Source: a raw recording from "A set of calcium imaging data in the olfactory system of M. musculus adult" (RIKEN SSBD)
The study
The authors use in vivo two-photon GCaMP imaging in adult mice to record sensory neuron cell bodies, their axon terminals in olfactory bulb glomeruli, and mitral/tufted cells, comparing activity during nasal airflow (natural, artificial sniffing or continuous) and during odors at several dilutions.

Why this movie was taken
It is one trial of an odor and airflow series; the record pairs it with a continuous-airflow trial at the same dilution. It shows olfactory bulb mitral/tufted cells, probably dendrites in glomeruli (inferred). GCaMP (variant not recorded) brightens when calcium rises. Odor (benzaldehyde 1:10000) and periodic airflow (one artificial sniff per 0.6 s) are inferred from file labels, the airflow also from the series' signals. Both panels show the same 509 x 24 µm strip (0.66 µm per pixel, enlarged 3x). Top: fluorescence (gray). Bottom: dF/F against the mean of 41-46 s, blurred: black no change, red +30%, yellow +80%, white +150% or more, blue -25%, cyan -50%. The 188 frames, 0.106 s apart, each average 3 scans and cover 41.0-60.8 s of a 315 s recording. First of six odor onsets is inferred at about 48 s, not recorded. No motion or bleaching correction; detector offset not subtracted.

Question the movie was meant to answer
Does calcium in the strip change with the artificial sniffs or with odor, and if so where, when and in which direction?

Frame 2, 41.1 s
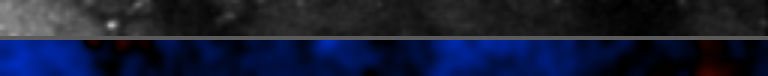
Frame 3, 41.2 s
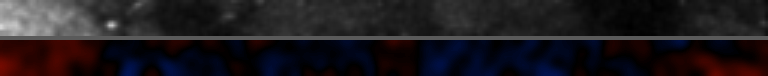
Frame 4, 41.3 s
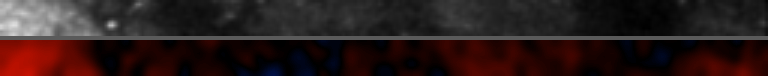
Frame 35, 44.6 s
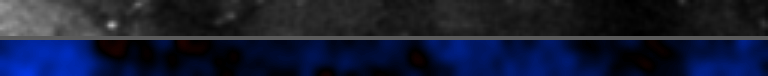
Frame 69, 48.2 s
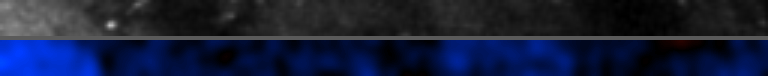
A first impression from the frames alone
Airflow and odor rank neighbouring glomerular compartments in opposite order. Seen: the end tuft has the largest sniff-locked swing (about 16% either side of its mean in the notes) but rises only about 100% with odor. The stretch before the middle barely follows sniffs (about 6%) yet gives the largest odor response, at or near the display ceiling at 49.1 s and still strongest at 49.5 s. A detector offset scales both values within one region, so it cannot create the difference in odor-to-sniff ratio. Known: sensory neurons can respond to both odor and air pressure. Inference: mechanosensitivity and benzaldehyde sensitivity are set separately for each receptor channel, or local inhibition filters sniff input differently. GCaMP nonlinearity and mixed neuropil remain alternatives.

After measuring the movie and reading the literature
Airflow and odor strength differ between bulb compartments
In one strip of one mouse's olfactory bulb, the compartment that follows artificial sniffs most strongly responds only moderately to benzaldehyde, while one about 0.2 mm away that follows sniffs weakly gives the largest odor response relative to its resting brightness.

The tests that would show why these compartments differ could not be run: there were no axon-terminal recordings, no pressure series, and only one of six odor onsets at one dilution. What follows is a contrast measured in one strip of one mouse.

Mitral and tufted cell dendrites gather in glomeruli, each fed by neurons carrying one receptor type. Airflow alone drives many of these inputs, leaving a calcium ripple with every sniff. The first reader proposed that compartments rank oppositely for airflow and benzaldehyde.

The measurement holds. The left end tuft swings 16-18% with each 0.6 s sniff, against 5-7% in M1, the stretch before the middle, and more than M1 in 28 of 28 odor-free cycles. At odor the order reverses in 4 of 4 peaks across two trials, for example 107 against 149%. The odor-to-sniff ratio is 6.7 in the tuft and 29.7 in M1. Among five compartments, 8 of 10 pairs reverse, one of them nearly tied.

In the continuous-airflow trial the sniff rhythm disappears and the odor order stays the same, so the ripple needs pulsed flow and the odor order does not.

Artefacts do not account for the ratio. Subtracting gap signal widens it. In-plane motion at the sniff frequency is at most 0.09 um and equally present without sniffs; undoing a power-law indicator response leaves a three- to fourfold gap. Averaging three scans affects all regions alike. Depth motion and unequal resting calcium were not measured.

Three results narrow the claim. In raw fluorescence the bright tuft is largest for both stimuli, so the reversed order is a product of dividing by resting brightness; only the ratio difference is independent of it. Without sniff pulses the tuft already fluctuates twice as much as M1 (SD 5.0 against 2.4%), so most of its larger sniff swing could reflect a generally more active compartment and not special airflow sensitivity. And over all tissue, gaps included, sniff and odor signals correlate positively.

The best explanation is that compartments differ in their mixture of ongoing or airflow-linked drive and benzaldehyde drive. Receptor mechanosensitivity, local inhibition, tufted-mitral mix and trace odorants all remain possible. Clean-air responses in 9.5% of superficial tufted but no mitral cells (PMC6597857) keep cell type alive.

The likely source, Iwata et al. 2017, was unavailable. The nearest paper I opened shows air and odor patterns differing between honey bee glomeruli (PMC8691435). What remains is a quantified mouse example, possibly already plotted in the source. Airflow gain, ongoing fluctuation and odor gain measured together across many glomeruli would settle it.

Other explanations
1) Higher general activity or excitability in the tuft (including cell-type mix and local inhibition), with weak benzaldehyde tuning: supported by the doubled fluctuation without sniffs; a paper I read found clean-air responses in 9.5% of superficial tufted and 0 of 89 mitral cells (PMC6597857). About 0.45.
2) Receptor-level mechanosensitivity set separately from odor tuning (first reader): compatible, untested. Against: point above. About 0.3.
3) Trace odorants in the carrier air preferred by the tuft: not excluded; swings exist before and after odor. About 0.1.
4) Indicator nonlinearity or unequal resting calcium: inverting a power law of exponent 1 to 3 at three offsets leaves tuft 4.7-6.6 against M1 16-28, so one shared power-law curve cannot explain it. Unequal resting states are untested; the tuft is 2.5 times brighter. My earlier argument that the tuft is unsaturated is weak: between trials its peak rose 1.47x and M1 1.30x, but M1 meets the display ceiling and rises 1.42x from grey. About 0.1.
5) Offset or shared neuropil: tested, ratio gap grows. About 0.02.
6) Motion: registered sniff-frequency movement is at most 0.09 um in plane and equally present with continuous flow; 1 um would change the tuft by under 1%, so in-plane motion is excluded. Depth motion was not measured; the spot's 2% change argues against it. About 0.03.

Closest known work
Nearest opened: PMC8691435 (passages), honey bee antennal lobe: clean air gives a glomerular pattern onto which the odor pattern is superposed; glomeruli 28 and 36 are inhibited by air but excited by 3-hexanol. Same: air and odor responses differ between glomeruli. Differs: insect; opposite sign, not ranked strength. Left as new here: a measured amplitude contrast in one mouse strip at mitral/tufted level, and even that may be in the unread source. It cites Carey et al. 2011 (rat, 50% of glomeruli respond without odor), Grosmaitre 2007 and Connelly 2015, which I could not read.
PMC7378796 (opened): mouse glomeruli and M/T cells lock to sniffs without odor; no comparison with odor amplitude per glomerulus in the passages read.
PMC6597857 (opened): artificial inhalation at 0.25 Hz; clean-air responses under 10% of cells, in sTCs but not MCs.
PMC2258318 (opened): rat M/T firing modelled with separate air and odor inputs per cell; no glomeruli.
PMC8059884 and PMC3610170 (opened): inhalation-linked glomerular signals, sniff-linked activity without odor.
PMC3027679 (abstract only): nasal flow rate reshapes bulbar odor responses.

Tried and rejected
Rejected as causes: detector offset (three levels), neuropil (gap trace at 0.7x and 1x), display clipping (color panel unclipped in the tuft; sub-blocks agree), in-plane motion (registration), shared power-law indicator response (exponents 1-3).
Rejected readings of mine: a 1 um odor shift of the spot (window artefact); the cross-trial saturation argument as strong evidence (weak).
Processing: each frame averages 3 scans (0.106 s), under a fifth of the 0.6 s cycle and the same for all regions, so averaging cannot make a fourfold contrast; the 4 um blur is small against 45-50 um ROIs. The excerpt (one of six onsets, one narrow plane) could make the ranking unrepresentative. The dF/F projection itself creates the reversed ORDER (absent in absolute units) but not the ratio difference. No near-duplicate frames.
Not testable: residual odorants, cell type, depth motion, dilution series, axon terminals, other onsets.

